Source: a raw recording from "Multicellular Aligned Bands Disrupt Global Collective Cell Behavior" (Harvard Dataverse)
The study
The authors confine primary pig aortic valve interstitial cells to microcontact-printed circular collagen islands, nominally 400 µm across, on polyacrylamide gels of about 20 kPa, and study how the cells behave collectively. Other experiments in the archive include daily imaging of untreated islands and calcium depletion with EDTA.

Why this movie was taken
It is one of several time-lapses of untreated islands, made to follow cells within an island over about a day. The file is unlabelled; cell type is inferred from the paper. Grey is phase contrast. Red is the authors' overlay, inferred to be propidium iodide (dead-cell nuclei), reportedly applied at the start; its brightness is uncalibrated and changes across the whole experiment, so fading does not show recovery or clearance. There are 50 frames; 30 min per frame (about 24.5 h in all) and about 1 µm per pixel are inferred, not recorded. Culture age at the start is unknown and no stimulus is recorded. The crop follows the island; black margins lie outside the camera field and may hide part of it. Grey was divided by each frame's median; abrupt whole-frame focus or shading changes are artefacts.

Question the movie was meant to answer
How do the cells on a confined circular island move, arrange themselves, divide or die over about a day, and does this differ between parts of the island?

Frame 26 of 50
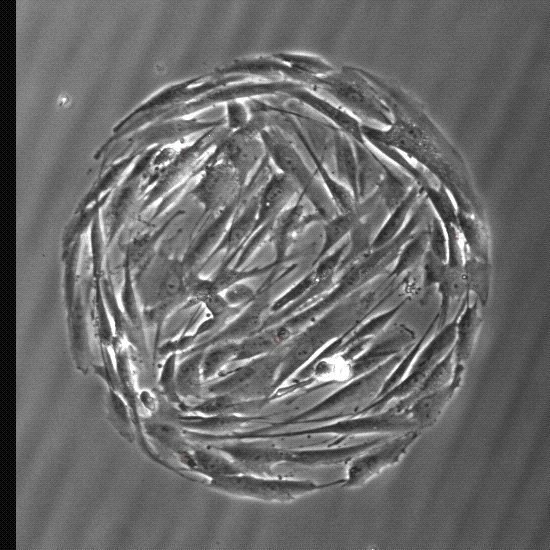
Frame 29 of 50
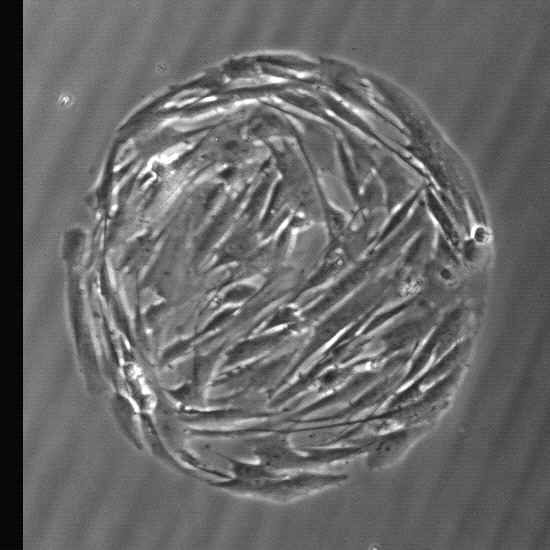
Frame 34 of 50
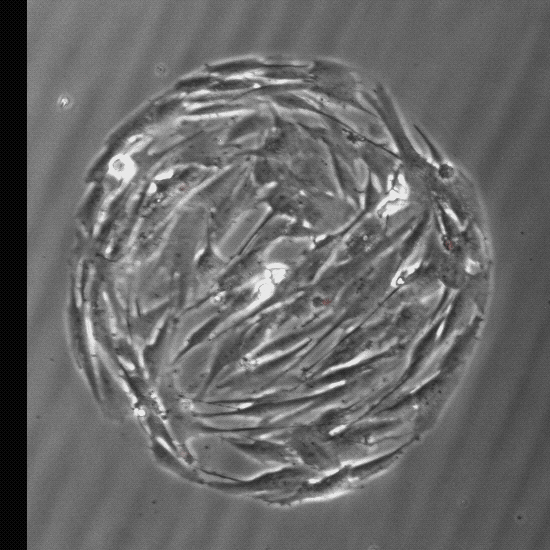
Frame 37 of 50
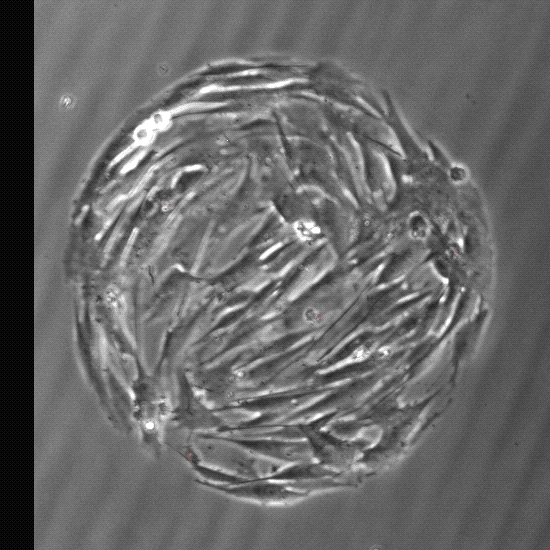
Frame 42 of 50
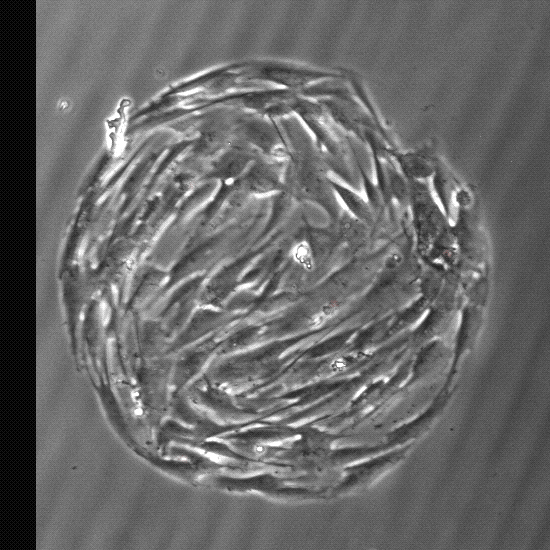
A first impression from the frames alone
Rim openings occur near two defect-like points of the cell alignment field. Once outlines are sharp, diagonal core cells and circumferential rim cells meet in two pointed convergences at opposite ends of the core. This resembles the bipolar pattern expected for a nematic in a disc with edge alignment, which has two +1/2 defects. The lower-left gap (about frames 35-40) and the upper-right notch and cleft (about frames 34-49) both open near these points. A long-lived stained nucleus also sits near each. In other tissues such defects concentrate stress and can coincide with cell death; a causal role here is a guess. The summary noted the misalignment but not the paired-defect geometry or the co-located dead nuclei.

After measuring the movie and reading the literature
No clear link between edge gaps and defects
On four small round islands of heart-valve cells, 6 of 15 traced gaps at the island edge lay near a point where cell alignment breaks down, against about 5 expected by chance, so the two conspicuous gaps that suggested a link do not establish one.

The decisive test came out against the claim: across four islands, 6 of 15 rim deficits lay within 30° of a +1/2 alignment defect, against 5.3 expected when the rim is rotated at random (p 0.44). Stress was not measured and cause cannot be tested here.

What is seen. Elongated cells aligned along a circular edge must carry a net defect charge of +1, usually as two +1/2 points. In the main island the net interior charge was +1 in 20 of 25 sharp frames, using a method that recovered a synthetic pair. One +1/2 sits at the lower left, as the first reader said. The other usual one lies at the top inside the island, not at the right rim. A displaced or extra +1/2 appears on the upper-right side in frames 32-39 and 41, well inside the rim. The described geometry is therefore half right.

Both openings are real: the lower-left gap (frames 34-38) and the upper-right notch (33-48). Over their first frames they are 2° and 5° from a +1/2. For these two alone chance gives p 0.015, but they are the events that suggested the claim. The notch later lies 38-48° from any +1/2 (frames 42-46), then 22-29° (frames 47-49).

The other islands. All three show two poles by eye, though in 12-1 they are not opposite. Their 11 deficits average 52° from the nearest defect, equal to chance (p 0.52). One pole in 6-2 was placed by eye; leaving it out does not change the conclusion.

What speaks the other way. Of the five largest deficits by area, three are within 30° (1.7 expected, p 0.21), including one each in 6-2 and 12-1. The five deepest show no such tendency (56° against 52°, p 0.61). With 15 partly dependent events and some doubtful small ones, a moderate effect of large openings remains possible.

Dead nuclei. Red is present at both rim sites in frame 1, long before the openings. In frames 1-12 stained nuclei were no nearer to defects than chance in any of four islands, which does not test deaths at the time of opening.

The likeliest reading, inferred, is ordinary disc alignment plus rim gaps that need no defect cause. Whether the local distortion precedes or follows the notch is unresolved at the inferred 30 min per frame.

The two-defect pattern of spindle cells in a disc is known (PMC8767198); holes near +1/2 pairs have been modelled in epithelia (PMC13469578). The source paper's text could not be opened. Nothing new is established beyond a suggestive coincidence in one island.

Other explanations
A. Defect-concentrated tension opens the rim. For: the two named openings; 3 of 5 largest by area near a +1/2; defect 1 precedes its gap. Against: 6 of 15 overall is chance; no large deficit was traced by the usual top defect; no stress measured. About 20%.
B. Opening, rounding or dividing cells disturb alignment and create the upper-right +1/2. For: it appears at about f32, with the notch (f33), often with a -1/2. Against: bright rounded cells may bias the tensor; order is unresolved at an inferred 30 min per frame. Concerns that one site; about 35% there, compatible with the main explanation.
C. Dead cells weaken the rim. For: stained nuclei near both openings. Against: red was at both sites from frame 1, about 16 h earlier by inferred timing; other stained nuclei have no opening beside them. About 10%.
D. Artefact: rejected for the two named openings (sharp, several frames); not excluded for small deficits elsewhere.

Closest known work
Nearest for the pattern: PMC8767198 (passages read), which reviews Duclos et al.: only two +1/2 defects when spindle cells are cultured in a disc; it also cites defect-induced apoptosis. Same: the two-defect pattern. Differs: no rim openings, no valve cells.
Nearest for openings: PMC13469578 (passages read), a model in which +1/2 pairs trigger interior holes in low-friction epithelium, citing MDCK experiments. Differs: simulated epithelium, not a confined fibroblast-like rim.
PMC10372565 (passages read): fibroblast density at imposed +1/-1 defects, attributed to division. Differs: ridged substrate, no gaps.
PMC5439518 (Saw et al., defects and cell death): not in the collection; known only as a citation in a check.
PMC11525174 (abstract only): monolayer rupture strength.
Left as new: nothing established; only the unproven coincidence of two rim openings with +1/2 sectors in one island.

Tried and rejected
First mask spilled on to background stripes; replaced by a fitted disc. Two gap detectors scored smooth lamellae and interior spaces as openings and were discarded. One also listed small deficits near the top defect at f46-50 (offsets 15° and 2°) that the third did not. The third finds both named openings, but some small deficits look like tracing errors.
6-2's rim pole was missed by the margin and placed by eye at 165°. Without it, 15 deficits give 61° vs 61°, p 0.48 (also a check° vs 60°, p 0.51); with it 46° vs 49°, p 0.36.
Stained nuclei, f1-12: mean distance exceeded the rotation mean in all 4 islands (rank p 0.63-0.78); this is before the openings, the frames are not independent, and main is out of focus then. It does not test death near the openings.
Processing limits: smoothing of 24 px blurs defect positions; the crop's black margin hides part of the left rim; main f1-25 are blurred, so rims were scored in f26-50 only. None of these could create the two openings seen directly, but they could shift defects and create small deficits. Deficits within an island are not independent, hence whole-island rotation. Several size subsets were tested without correction.

